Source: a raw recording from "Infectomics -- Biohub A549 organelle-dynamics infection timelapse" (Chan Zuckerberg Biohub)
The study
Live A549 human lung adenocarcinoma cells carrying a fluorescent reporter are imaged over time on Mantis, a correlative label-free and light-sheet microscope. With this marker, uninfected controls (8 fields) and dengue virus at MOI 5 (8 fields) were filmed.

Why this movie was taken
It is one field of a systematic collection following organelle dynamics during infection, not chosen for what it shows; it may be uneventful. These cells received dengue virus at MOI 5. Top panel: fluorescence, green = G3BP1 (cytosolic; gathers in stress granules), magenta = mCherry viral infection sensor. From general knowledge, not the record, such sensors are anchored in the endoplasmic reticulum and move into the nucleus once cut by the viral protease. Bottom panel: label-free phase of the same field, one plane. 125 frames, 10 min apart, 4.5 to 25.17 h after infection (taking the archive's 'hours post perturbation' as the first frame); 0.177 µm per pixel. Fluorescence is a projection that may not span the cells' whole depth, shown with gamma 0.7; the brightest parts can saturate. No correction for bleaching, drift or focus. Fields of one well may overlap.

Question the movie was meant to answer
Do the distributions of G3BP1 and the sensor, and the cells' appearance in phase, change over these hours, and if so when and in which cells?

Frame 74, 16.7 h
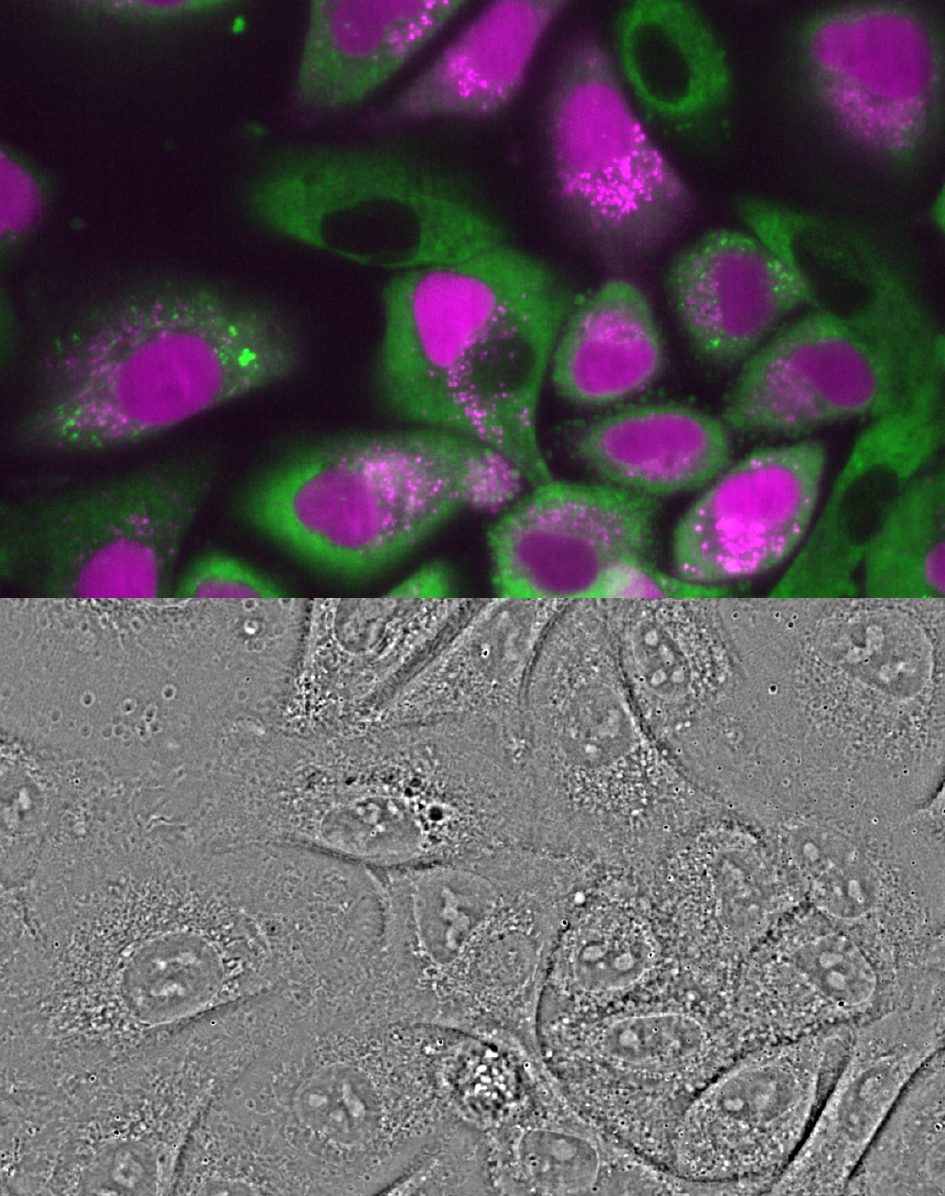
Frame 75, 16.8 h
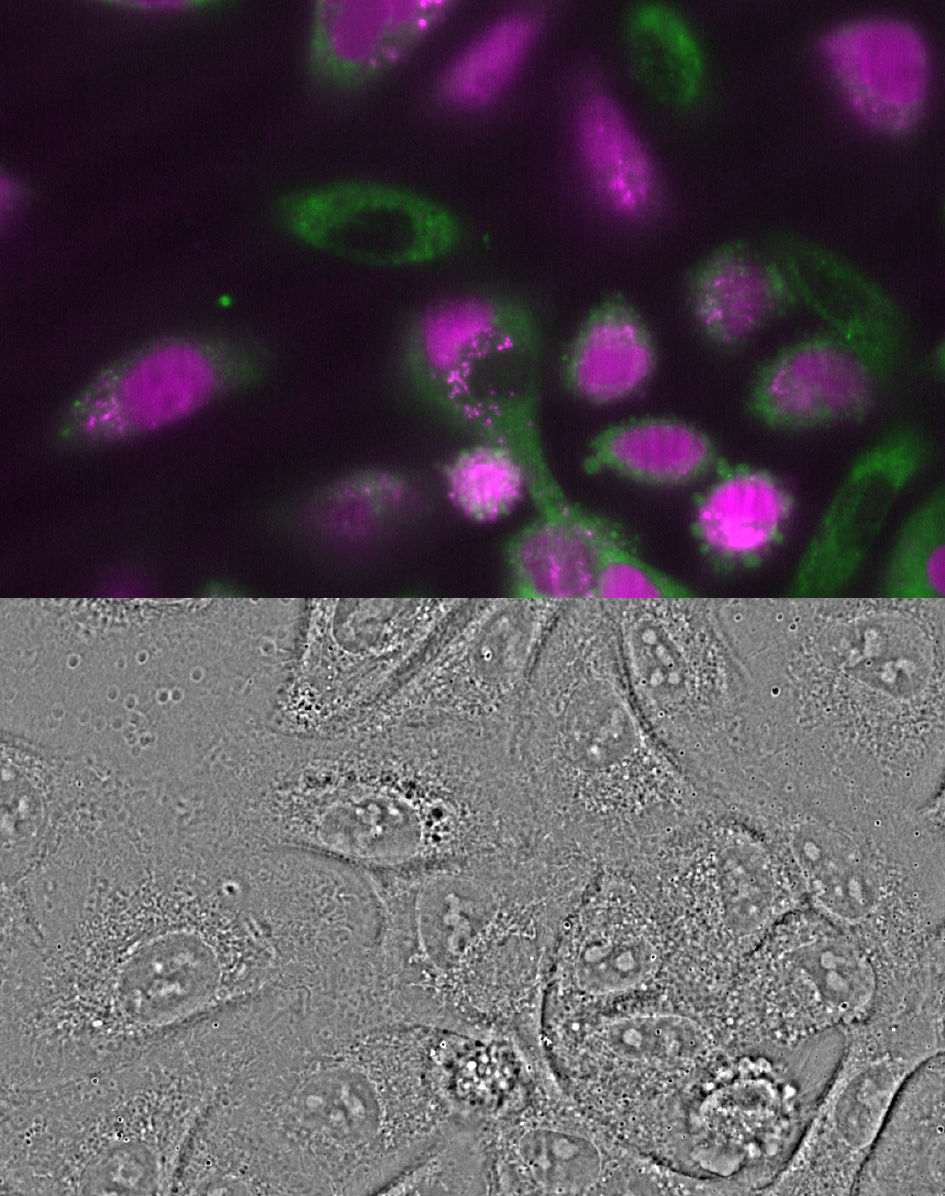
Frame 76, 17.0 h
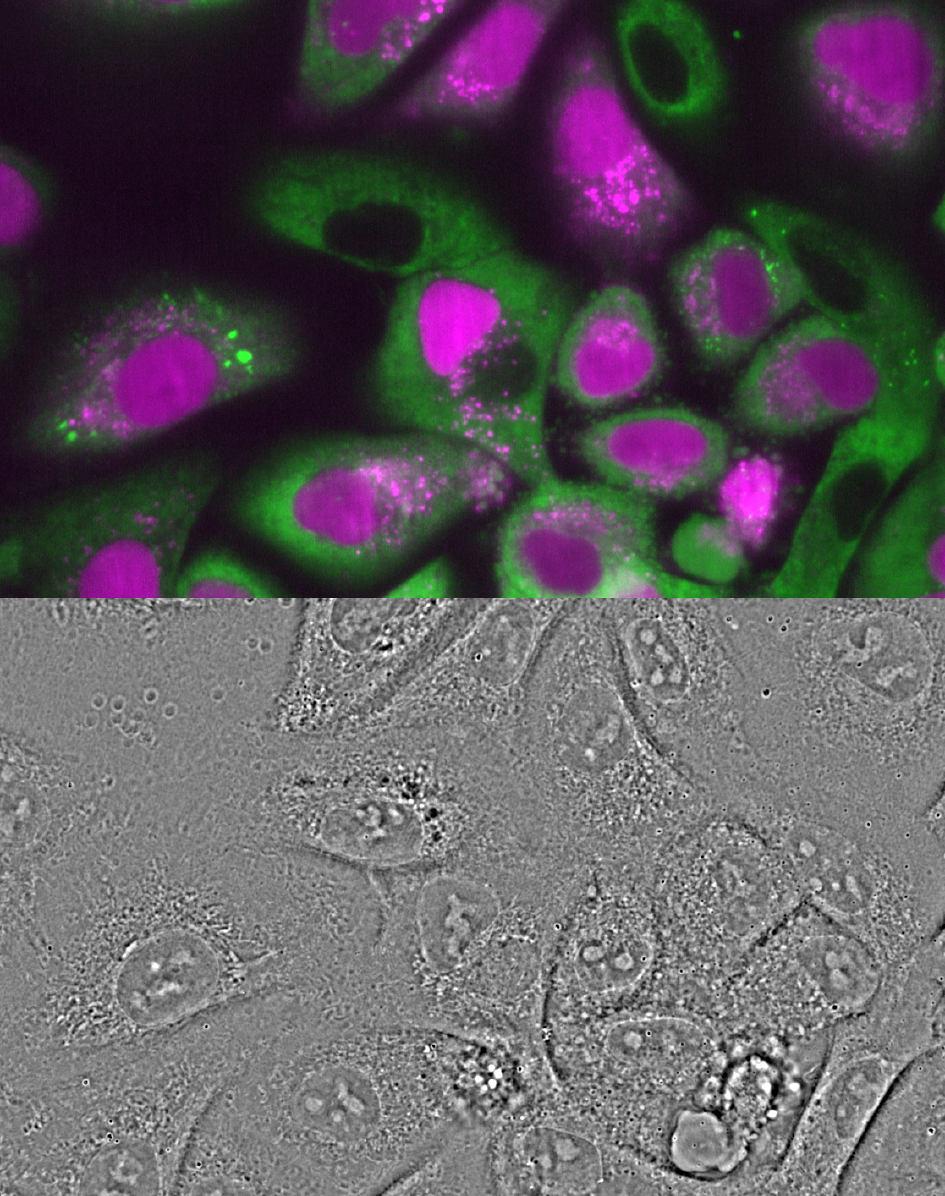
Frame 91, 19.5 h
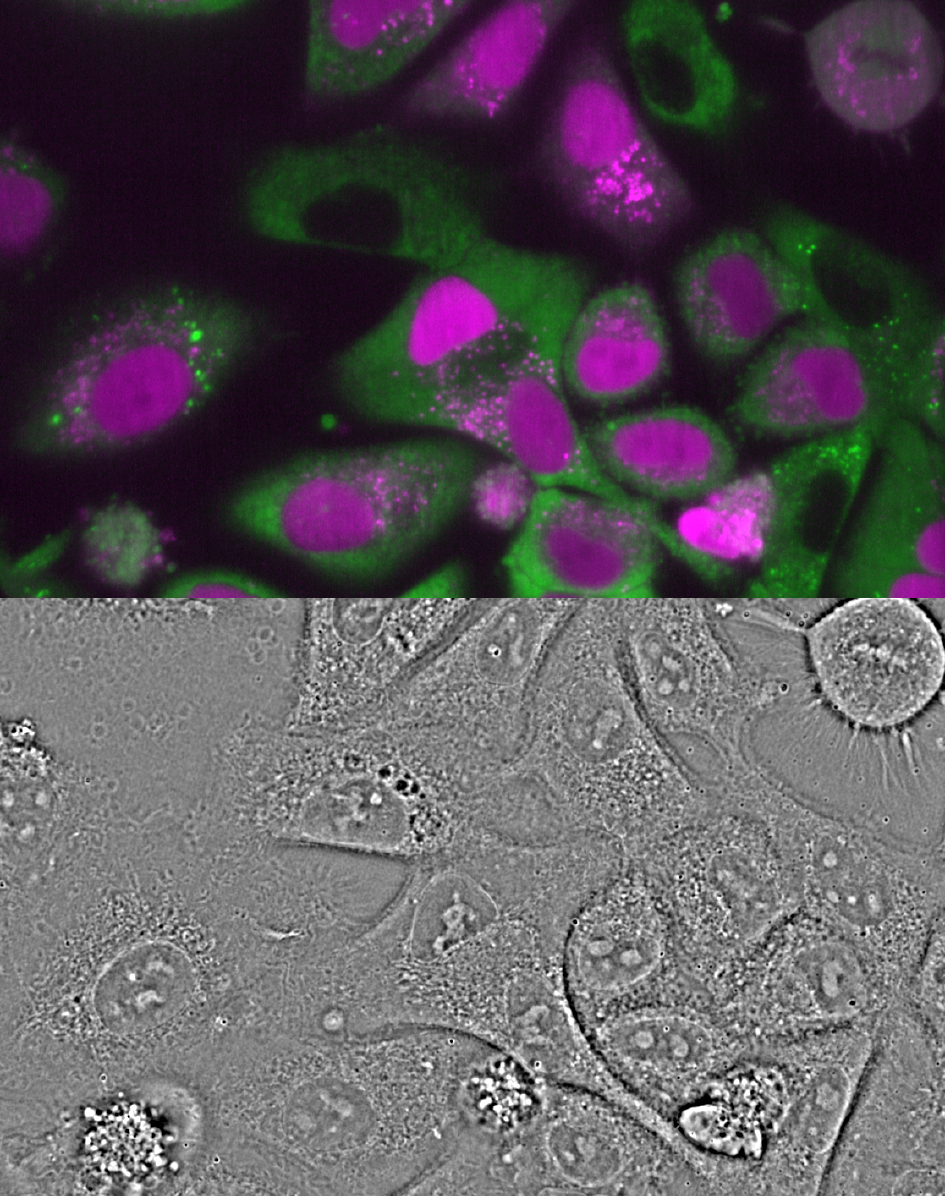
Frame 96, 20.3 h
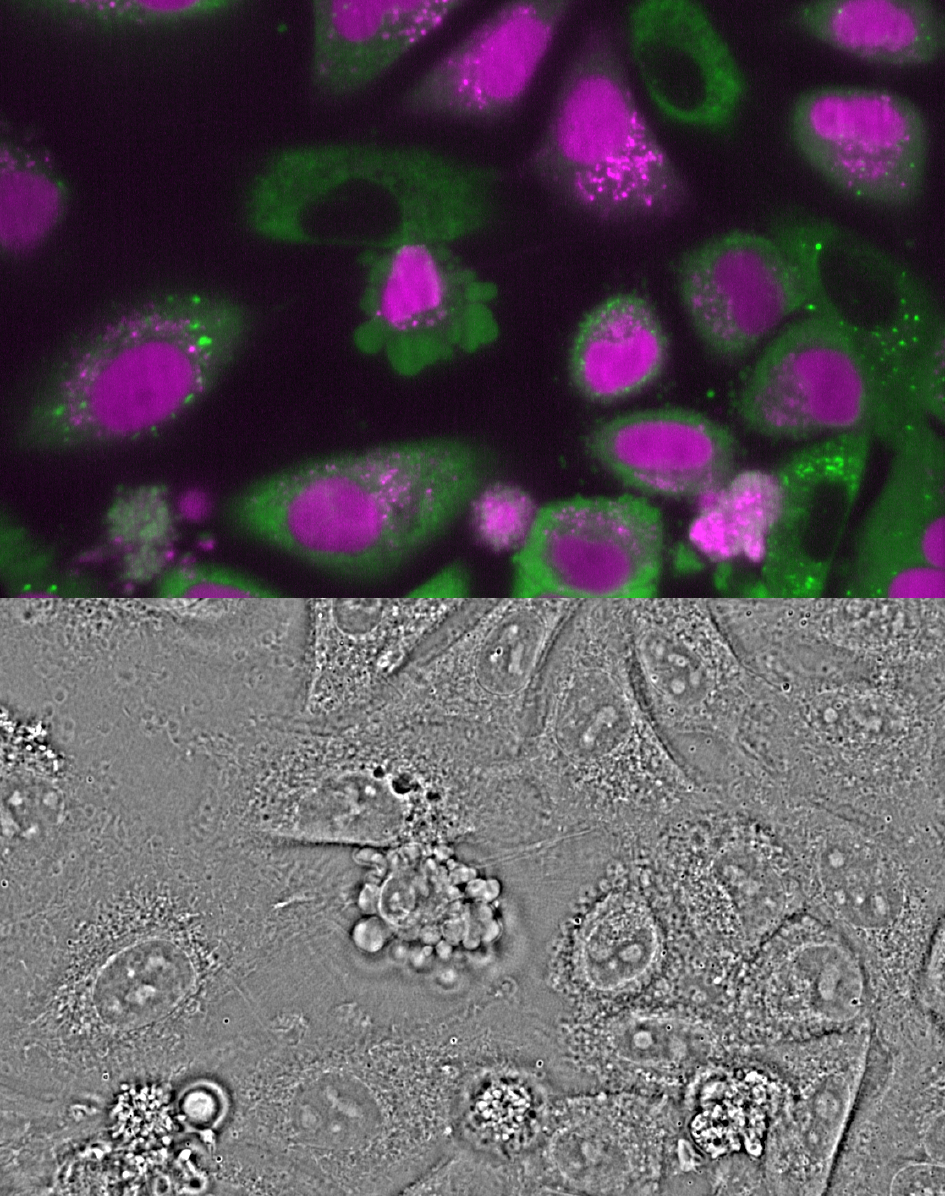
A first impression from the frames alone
A second nucleus may travel through a cytoplasmic bridge into the central cell, and both then die within one frame. Seen: the central cell has a process toward the lower edge from about 16.2 h. In the higher fluorescence plane at 16.8 h it looks like a continuous strand leading to other sensor-bearing material. A nucleus then moves along this route (18.2-19.2 h). By 19.8 h both nuclei sit in apparently unbroken G3BP1-containing cytoplasm, and at 20.3 h only one collapsed body remains. Inference: this could be cell fusion, nuclear translocation through a bridge between incompletely separated sisters, or a cell crawling under or over the central cell. The lower mCherry of the arriving nucleus argues against long-shared cytoplasm but not against recent merging. The notes left fusion open; the pre-existing process makes a bridge worth testing.

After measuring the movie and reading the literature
Second nucleus enters a cell before shared collapse
Once, in one of five movies looked at, a neighbour's nucleus in a dengue-exposed lung cell culture slid along an existing process into another cell's outline, and 80 to 100 minutes later both disappeared into one collapsing mass; whether the two cells had merged or were only tightly pressed together could not be tested.

The tests that would decide this could not be run: a depth reslice or membrane channel is not in these movies, and mCherry in the arriving nucleus before contact could not be measured. What follows is one event in one of five movies; the other four were sampled sparsely.

Seen: a nucleus enters the central cell's outline, and both are lost together. By about 16 h the central cell extends a thin process towards the lower edge. At 16.8 h, in a focal shift shared by every movie viewed, it looks continuous over the bottom cell. Sensor puncta move into it. A neighbour that entered from the lower edge passes across the bottom cell, its nucleus pale with overlapping green; by 19.0 h that nucleus lies in the process and moves inward until 20.2 h.

For merging: the arriving nucleus becomes as empty of G3BP1 as others (0.025-0.034 against 0.022-0.032), so no thick layer of the central cell covers it. No phase edge or G3BP1 gap is visible between the nuclei. Body, tail and both nuclei disappear between frames 95 and 96, leaving one resolved mass, though the arriving nucleus was not followed into it.

Against: a brighter G3BP1 wedge persists behind the nucleus, about twice the central level at 19.3-19.7 h and 1.3-fold at 20.2 h, when free mixing should take minutes. A nucleus plugging the neck could explain this but is untested. Nuclear mCherry ratio falls from 2.0 to 1.4, but the central nucleus falls against five of five unconnected nuclei, and the automatic null (0 of 239 windows) is incomplete. The nuclei stay 1.4-fold apart, while one binucleate cell elsewhere held 0.95-1.14. The central fall begins at frame 84, just before the nucleus emerges; that suits sharing, but a failing cell might do the same, although the one control that could be tracked rose. Some true contacts here barely dip.

The fluorescence is a projection and phase is one plane, so superposed or tightly abutting cells could look seamless, and two corpses could look like one. Projection cannot make the nucleus travel.

I therefore rate merging about 45% and close crawling with joint collapse about 47%. Dengue's role is untested. The nearest opened paper, PMC2812493, shows bronchial epithelial cells, possibly nuclei, moving along bridges without virus. Left as new is at most this single transit followed by joint collapse. The archive reports nothing on it.

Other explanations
1) An intact neighbour crawls and wedges tightly beside or under the central cell, and both then round up or die together, or one drags the other: about 47%. FOR: persistent G3BP1 step and own tail; incomplete mCherry equalisation; central mCherry loss may be pre-death change; tight contacts can lack a dark gap here. AGAINST: no visible front; no cytoplasm of its own ahead of the nucleus; nucleus G3BP1-empty; the 1 of 1 pre-death control nucleus tracked rose before collapse (0.54 to 0.74).
2) Incompletely separated sisters with an old bridge: about 5%. No link to the lower edge in sampled frames 1-66; process appears at frames 70-73. A link outside the plane or field is not excluded.
3) Projection effect: superposed cells made to look like one. This is a form of rival 1 and can produce the seamless look and the single corpse; it cannot produce the nucleus's movement.
4) Splice, focus or drift as the source of the whole sequence: about 3%. Frame 75 is a focal shift shared by all movies viewed; frames 76-95 are continuous and frame 96 differs from 95 by a local collapse.

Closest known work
NEAREST OPENED: PMC2812493 (passages): uninfected human bronchial epithelial cells; apparently whole cells migrate through tubular bridges, and the authors say nuclei alone might be transported. Same: airway-derived epithelium, a nucleus moving along a connection. Differs: no virus, long bridges between cell islands, no shared collapse. Left as new: at most one example of nuclear transit into a neighbour's outline followed by joint collapse in a dengue-exposed culture, with merging unproven.
PMC9640912 (passages): an ER-anchored, protease-cleaved, nuclear-going dengue reporter of the kind assumed here; searching it for fusion and syncyt- returned no cell-fusion passage.
PMC6071280 and PMC3118360 (not opened, abstracts): flavivirus E protein fuses insect cells; the latter calls syncytia a characteristic flavivirus cytopathic effect.
PMC7767512 (not opened, abstract): mosquito-cell assay of Zika/dengue E-mediated fusion.
PMC11166935 (not opened, abstract): label-free imaging of SARS-CoV-2 syncytia and death.
The search covers open titles and abstracts only.

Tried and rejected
Bottleneck-path test for a boundary: failed, endpoints landed on neighbours or granules and known separate cells scored as joined. Arriving-nucleus mCherry before frame 88: failed, the mask picked up the bottom cell's nucleus. Stress-granule loss on merging: counts flat and contaminated by neighbours. mCherry convergence as proof: rejected, the central nucleus falls against 5 of 5 unconnected nuclei; the automatic null is incomplete. Second pre-death control: tracking failed. Full G3BP1 equalisation: not upheld by the ring measurement. Same-well fields as second views: no overlap found.

